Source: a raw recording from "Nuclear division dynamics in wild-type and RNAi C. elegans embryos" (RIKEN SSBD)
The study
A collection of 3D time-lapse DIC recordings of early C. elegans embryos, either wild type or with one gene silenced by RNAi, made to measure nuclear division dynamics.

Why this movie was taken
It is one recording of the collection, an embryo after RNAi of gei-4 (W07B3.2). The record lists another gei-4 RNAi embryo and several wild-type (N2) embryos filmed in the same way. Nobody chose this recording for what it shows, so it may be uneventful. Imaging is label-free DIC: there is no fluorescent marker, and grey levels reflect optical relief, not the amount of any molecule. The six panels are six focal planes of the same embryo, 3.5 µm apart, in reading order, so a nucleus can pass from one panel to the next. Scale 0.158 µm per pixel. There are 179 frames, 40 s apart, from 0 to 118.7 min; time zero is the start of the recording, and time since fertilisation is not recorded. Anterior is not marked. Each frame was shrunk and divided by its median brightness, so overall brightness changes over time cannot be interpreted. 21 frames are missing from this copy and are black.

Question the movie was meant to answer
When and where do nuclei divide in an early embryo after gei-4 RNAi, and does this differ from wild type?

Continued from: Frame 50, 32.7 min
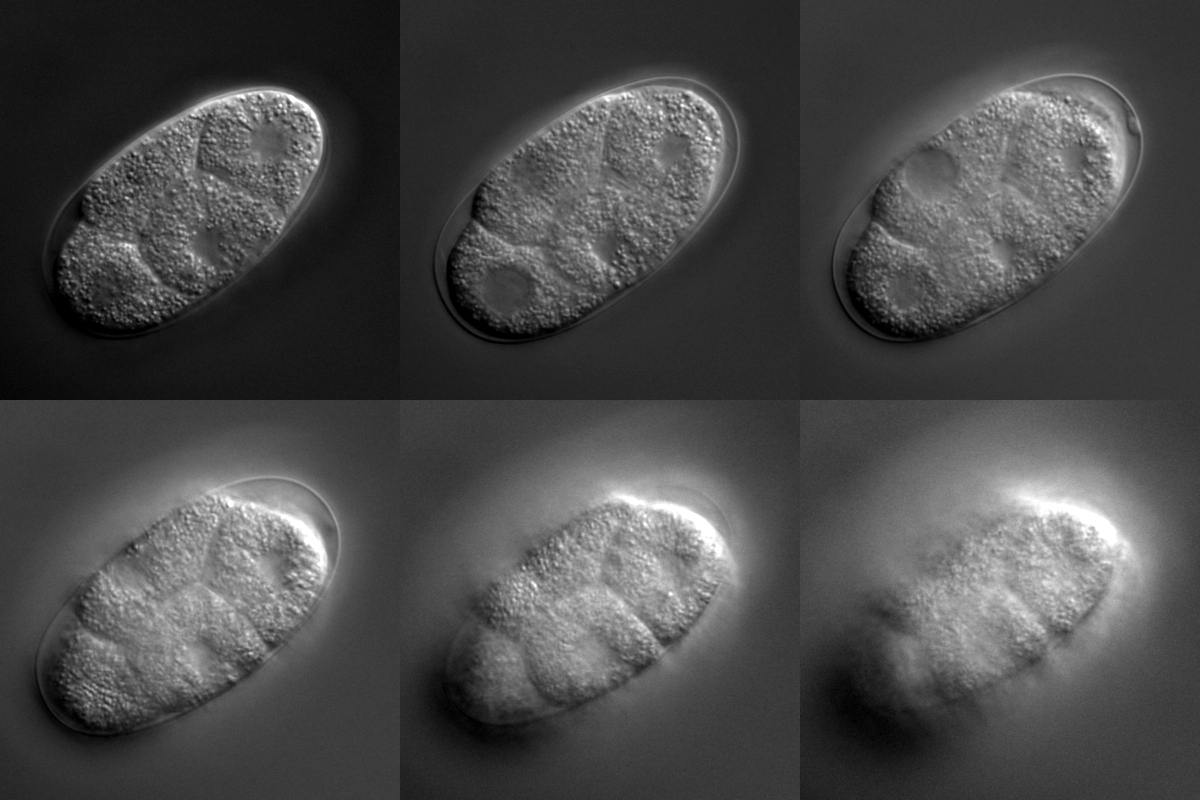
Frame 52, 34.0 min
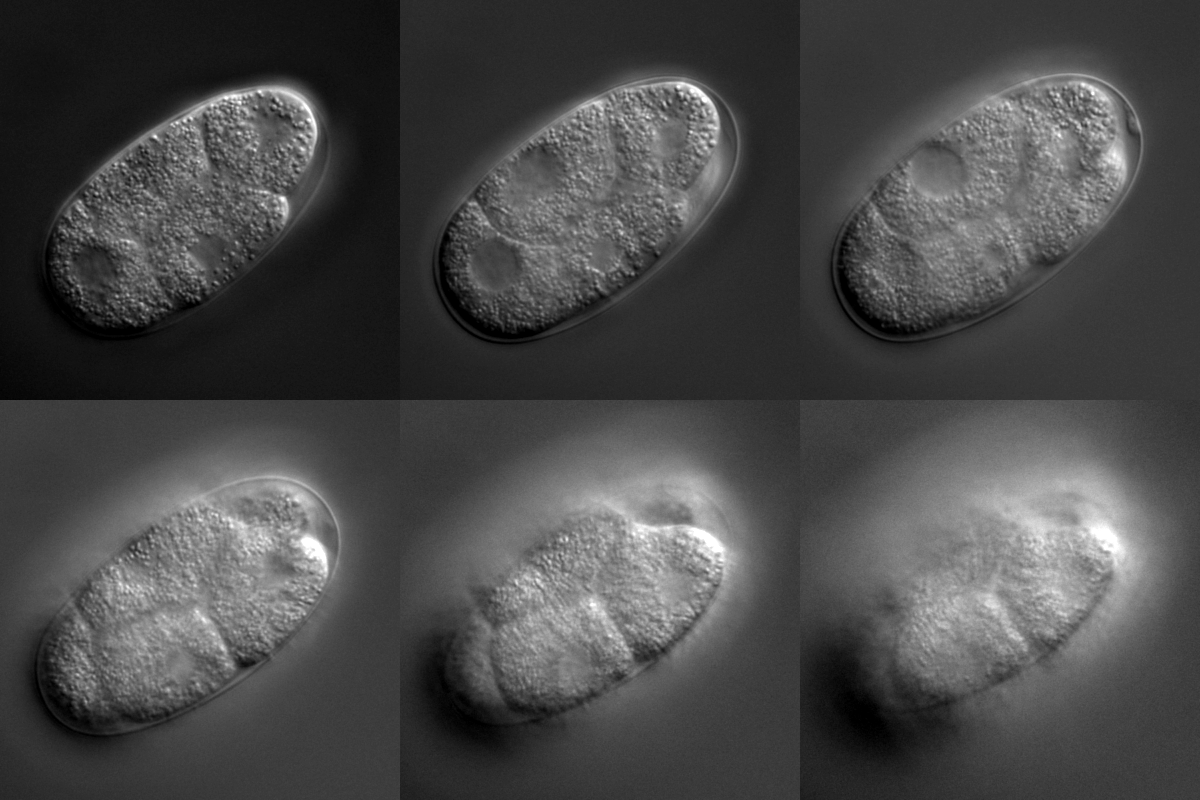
ABa and ABp are in cytokinesis along the depth axis, which in an embryo lying on its side is left–right. A notch deepens in the anterior cortex of ABa from 33.3 min, and by 34.0 min a granular lobe bulges into the shell space in the fourth plane, separated by a cleft from a deeper lobe. Clear areas in shallow and deep ABa probably mark spindle poles or chromosomes rebuilding nuclei. ABp likewise has a shallow clear area and a separate-looking rounded body below it.

Together these show the two AB daughters elongating and pinching in step, which accounts for the sudden rearrangement in depth at 32.7 min. In wild type, this division separates left from right AB descendants, and chiral cortical flows skew both spindles during it (PMC7394549); a skew cannot be measured across so few planes.

EMS and P2 keep large, round nuclei, so the AB daughters again lead, and order and axis look wild-type. Completed partitions are not yet clear.

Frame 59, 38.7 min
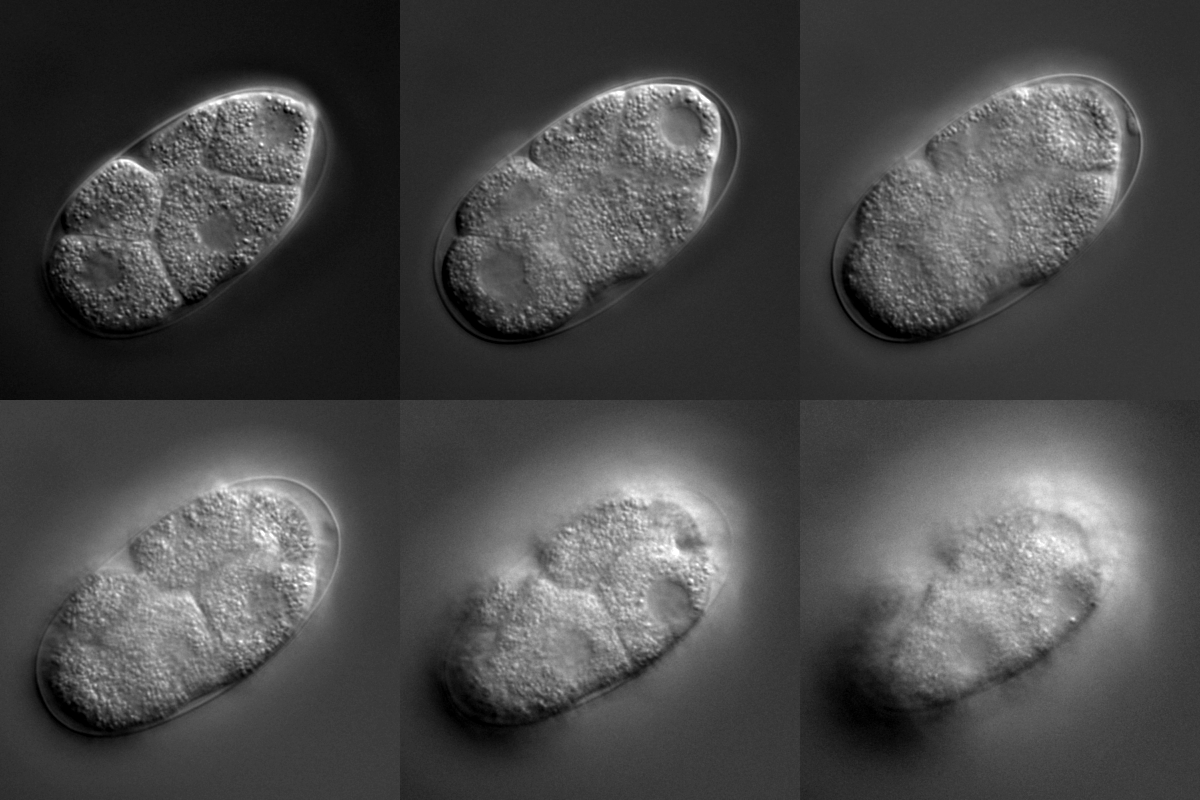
EMS has now gone through mitosis and is in cytokinesis, separating presumed MS from E and taking the embryo toward seven cells. Its round nucleus fades from 34.7 min and is no longer recognisable by 36.0 min, placing envelope breakdown around then. The cell lengthens, a notch appears in its outer cortex by about 38.0 min, and by 38.7 min the posterior product is walled off in the first plane, though middle planes still look open. Its clear zone is probably a spindle pole or re-forming nucleus.

EMS follows the AB daughters by about 4–5 min. It divides roughly along the long axis, consistent with wild type, where P2's Wnt and Src signals orient its spindle and polarise E's fate; fate is not visible here.

The AB divisions have meanwhile finished: ABa has paired shallow and deep nuclei, and ABp a clear shallow nucleus and a fainter deep one. P2 keeps its nucleus, so the AB, EMS, P2 order still looks normal after gei-4 RNAi.

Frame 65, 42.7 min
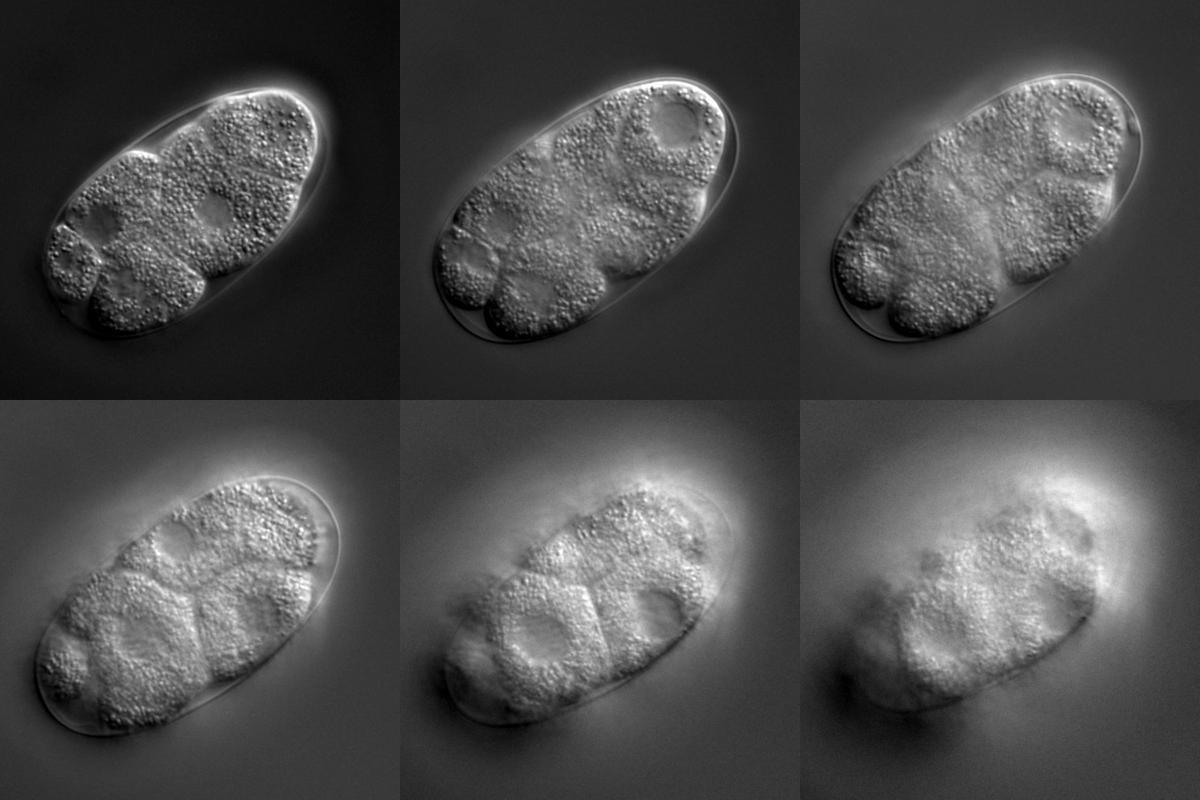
P2 has divided last of the four-cell founders, into a small posterior cell, presumably P3, and a larger one, presumably C, bringing the embryo to eight cells. Its bounded nucleus at 38.7 min has dispersed into a diffuse clear area by 40.0 min, placing envelope breakdown between those times. By 40.7 min P2 is elongated and its posterior cortex notched, and by 41.3 min a deep cleft separates the products. The furrow follows that of EMS by about 2.7 min, again in the expected order.

The unequal sizes suggest P2 kept its polarity. P3 lies beside E and C on the presumed dorsal side, as in wild type, where P2 reverses its polarity under cues from EMS.

E has rebuilt a round nucleus by about 40.7 min, and a clear area in the deeper planes is probably that of MS. The four AB granddaughters remain in interphase; the deep ABp daughter's nucleus sharpens and probably enlarges. Despite gei-4 RNAi, there is no clear departure from wild type.

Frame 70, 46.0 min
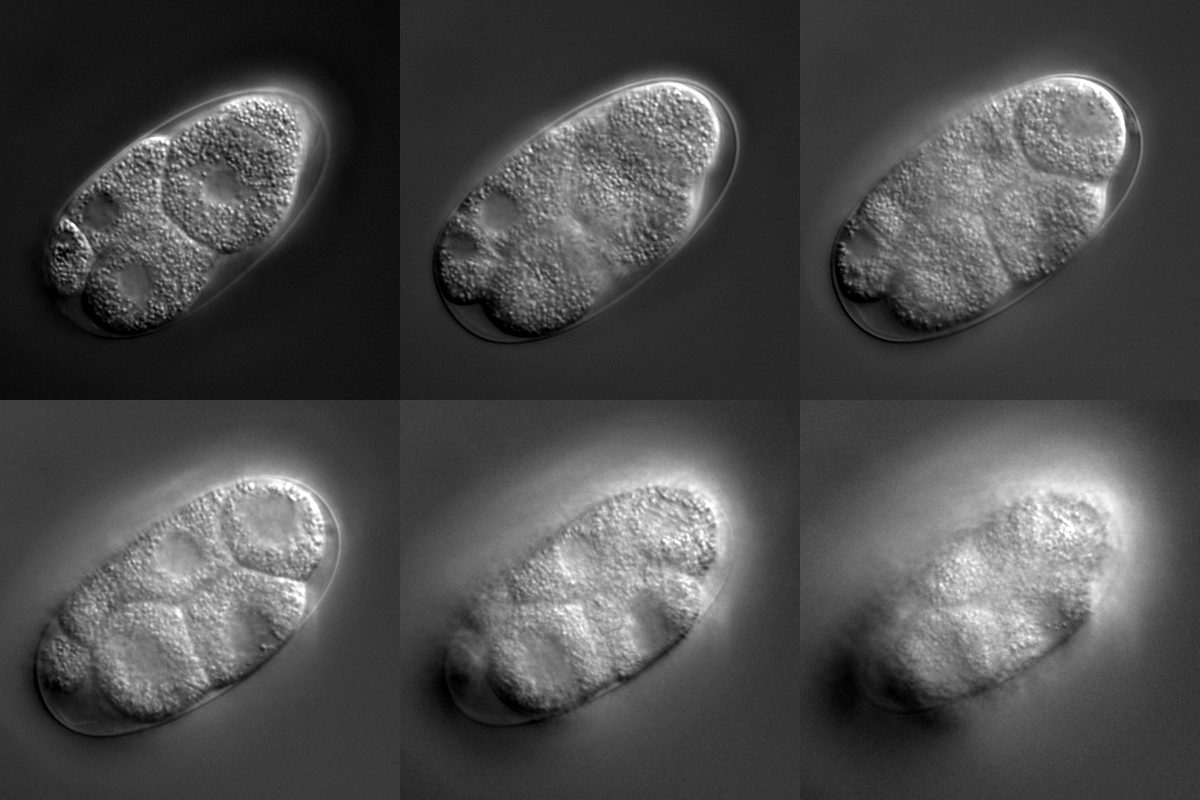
The eight cells are rearranging in depth while the AB granddaughters apparently approach mitosis. The anteriormost AB granddaughter, a daughter of ABa, sinks: its nucleus, clear in the second and third planes at 42.7–43.3 min, is best seen in the third at 44.7 and the third and fourth by 46.0, a shift of several micrometres. Its cousin, the shallow ABp daughter, spreads forward over it and fills the anterior of the first plane, where the border between them has gone. The shell does not move, so cells are sliding past one another rather than drifting through focus. In wild type the AB descendants of one side also shift relative to their partners at this stage, which breaks left–right symmetry; side is not marked here.

Both AB cells also become rounder and more sharply bounded, fitting rising cortical tension before mitosis; their nuclei persist, and I see no spindle or furrow. C's compact nucleus becomes sharp in the first plane, and those of E and P3 lie side by side just below it on the opposite flank. All three look to be in interphase, retaining the expected delay in the posterior lineages, with no clear gei-4 effect.

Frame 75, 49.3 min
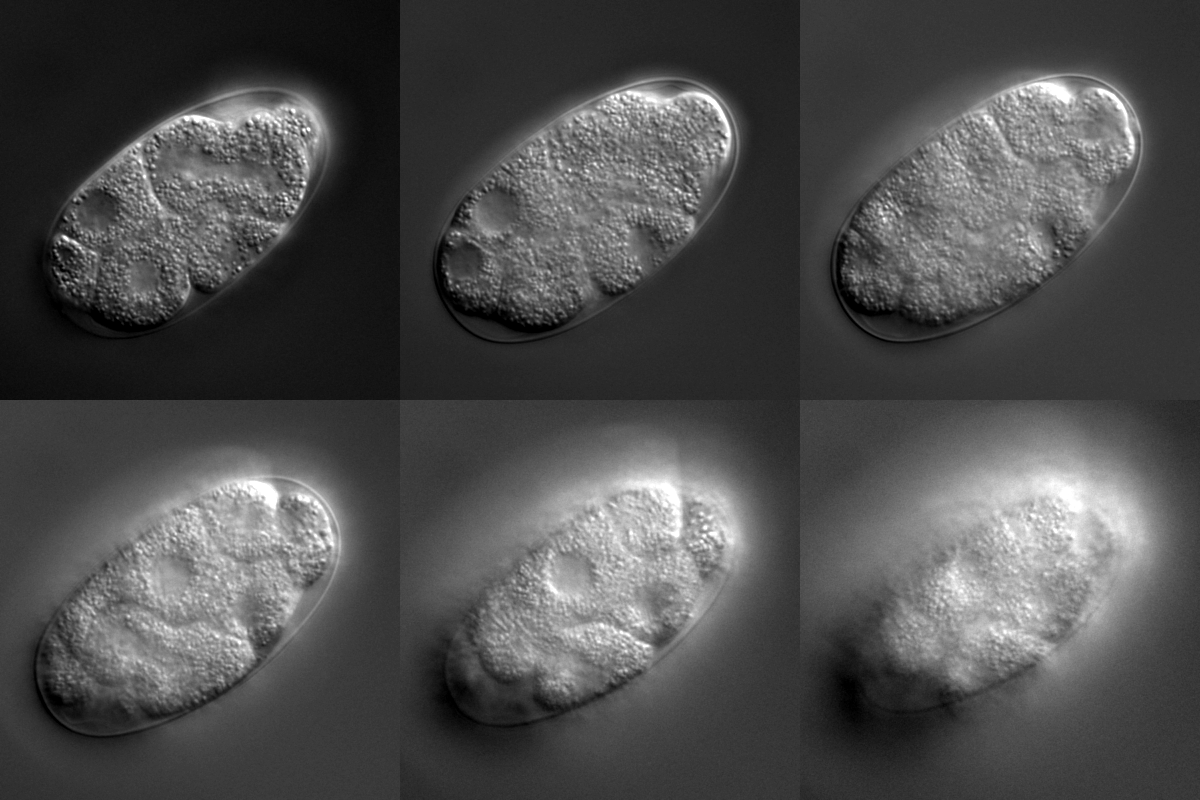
The AB lineage has entered its next round of division nearly in step, and at least two granddaughters are now starting cytokinesis. The shallow AB cell's nucleus becomes a bar by 47.3 min, placing envelope breakdown around then, and the granule-poor zone has stretched across the cell by 48.7 min, as expected of an elongating anaphase spindle. By 49.3 min its outer cortex is notched near the spindle's middle, and a cleft pinches the anteriormost AB cell. The large deep nucleus also disperses after 46.7 min and its cell elongates. The fourth AB cell is probably the one on that same flank, spreading toward the shallow planes without a clear nucleus, though it may simply be pushed upward.

Round nuclei persist in four cells: C in the shallowest plane, P3 and E side by side just below, and a deep central cell, which timing and position suggest is MS. These furrows come about 16 min after those of ABa and ABp, slightly longer than the 14 min of the previous round. This supports the premitotic rounding inferred at 46.0 min, and lineage order still looks normal after gei-4 RNAi.

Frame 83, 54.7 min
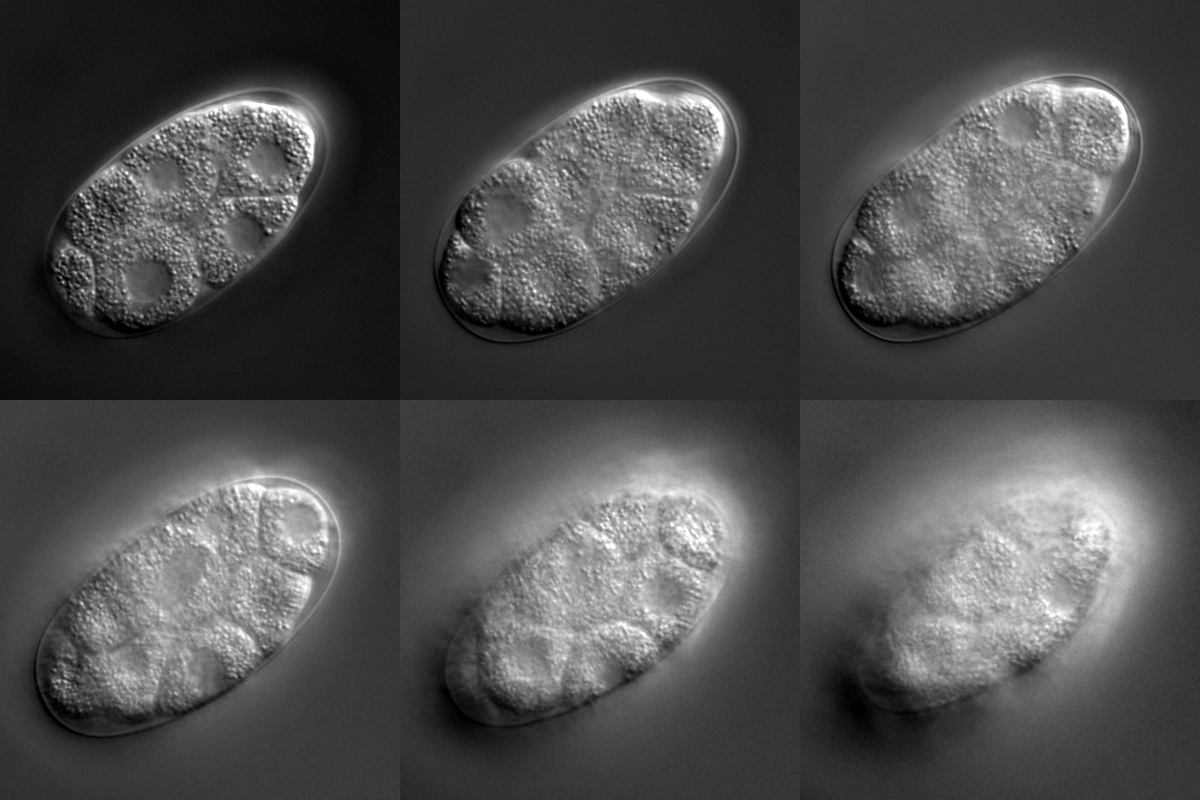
The AB lineage has completed its third division, bringing the embryo to about 12 cells: eight AB descendants plus presumed MS, E, C and P3. By 54.7 min I can trace eight probable AB nuclei through the planes. The fourth AB cell now appears to have divided too, largely along depth, leaving a shallow nucleus and a deep one on that flank; its 49.3 min spread was therefore mitotic rather than passive.

The shallow AB cell's daughters have compact, close-set nuclei by 51.3 min, which then enlarge and move apart toward their cell centres, as expected of nuclear import and microtubule-based centring. The anterior clefts meanwhile close into straight contacts, probably because cortical tension falls after cytokinesis and adhesion spreads.

The MS nucleus stays sharp in the fifth plane until 52.7 min, then blurs there while a softer disc remains one plane shallower. It may be entering late prophase or rising. E, C and P3 remain in interphase, keeping AB ahead as in wild type.

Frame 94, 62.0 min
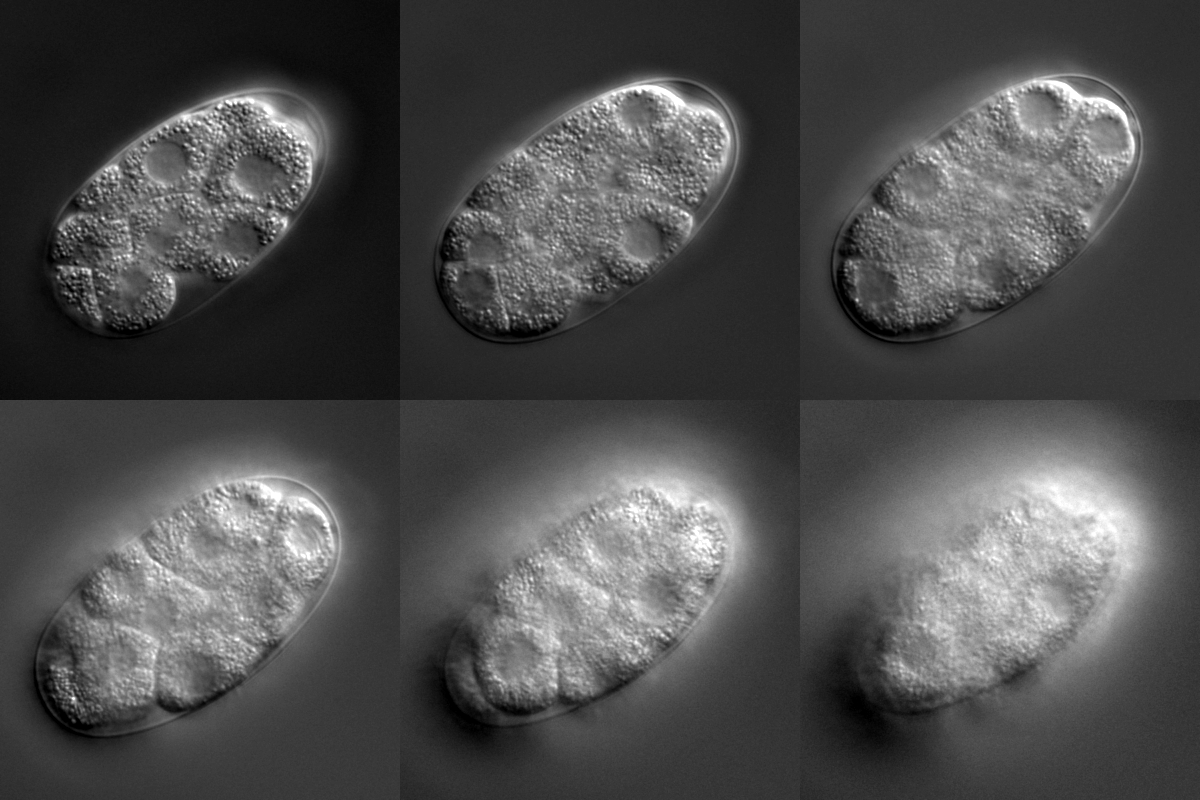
Three of the four non-AB cells have now divided, bringing the embryo to about 15 cells while the AB cells and P3 remain in interphase. MS goes first: its nucleus is lost by 55.3 min and a cleft cuts through its former position by 57.3 min. E, the cell beside P3, follows within about a minute. Its nucleus is still bounded at 56.0 min, and by 57.3–58.0 min two smaller ones lie either side of its place: Ea toward the anterior on that flank and Ep next to P3. C is last: it rounds by 58.7 min, its nucleus disperses and the cell stretches by 59.4–60.7 min, and by 62.0 min its two daughters lie apart, leaving a gap under the shell.

MS and E divide about 19 min after EMS furrowed, and C about 20 min after P2. The MS, E, C order matches wild type, where each founder sets its own cycle length, so neither order nor spacing suggests a gei-4 effect. E's position beside P3 and opposite C also fits the EMS and P2 divisions at 38–41 min. AB nuclei are large and still bounded.

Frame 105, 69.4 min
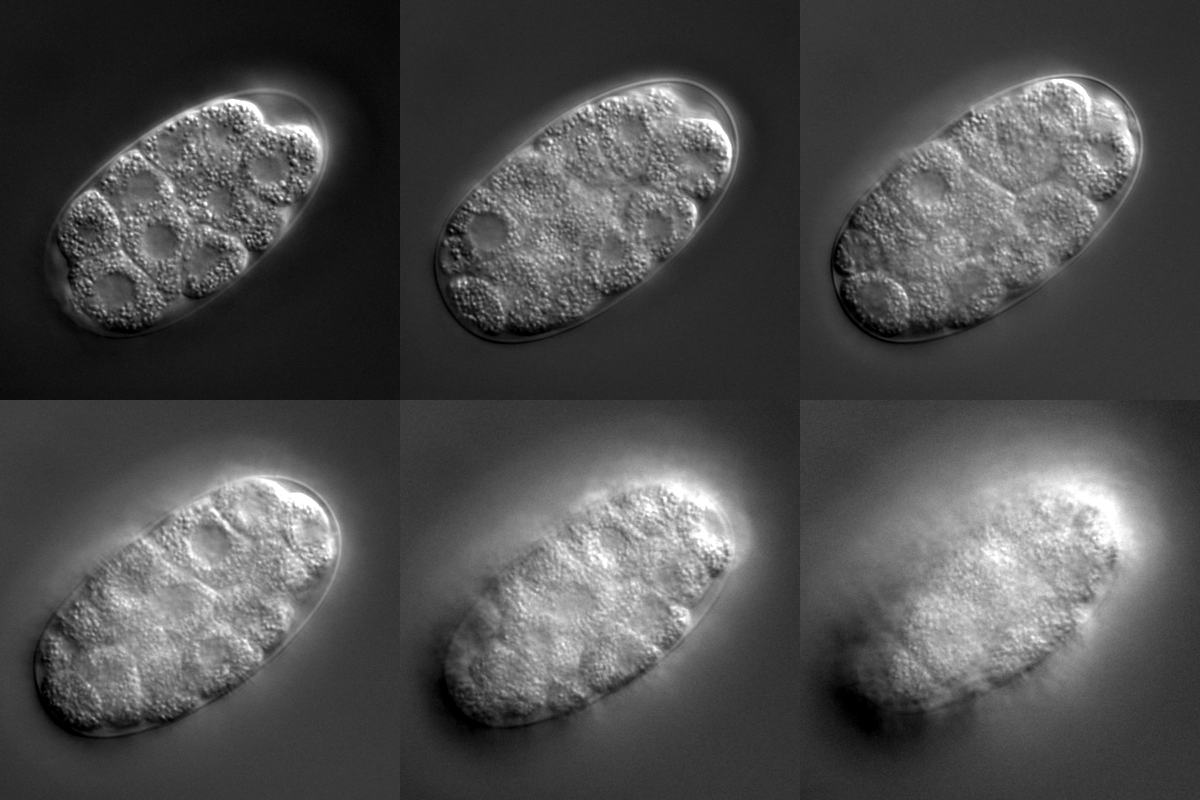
The AB lineage goes through its fourth near-synchronous division, which would bring the embryo to about 23 cells if all eight AB cells took part. I cannot trace every pair through the planes. Shallow AB nuclei stay bounded until about 65.4 min. By 66.7 min several have dispersed and their cells are stretching, so envelope breakdown falls mainly in between; the large posterior nucleus in the deep planes fades then too, suggesting an AB cell. New partitions are visible by 68.0 min, and compact daughter nuclei by 69.4 min. Several are smaller than the nuclei before division, consistent with recent reassembly in smaller cells.

The C daughters in the shallowest plane and the two E daughters keep round nuclei throughout, while an AB daughter moves into the gap beside the posterior C daughter. P3 probably divides as well, about 26 min after its birth: its nucleus is last bounded at 66.0 min, its cell becomes an oval at 66.7–67.4 min, and a bounded nucleus is back by 69.4 min, though I cannot resolve both products. This AB round follows the last by about 18 min rather than 16, as expected from the gradual lengthening of wild-type cycles. I see no clear gei-4 effect.

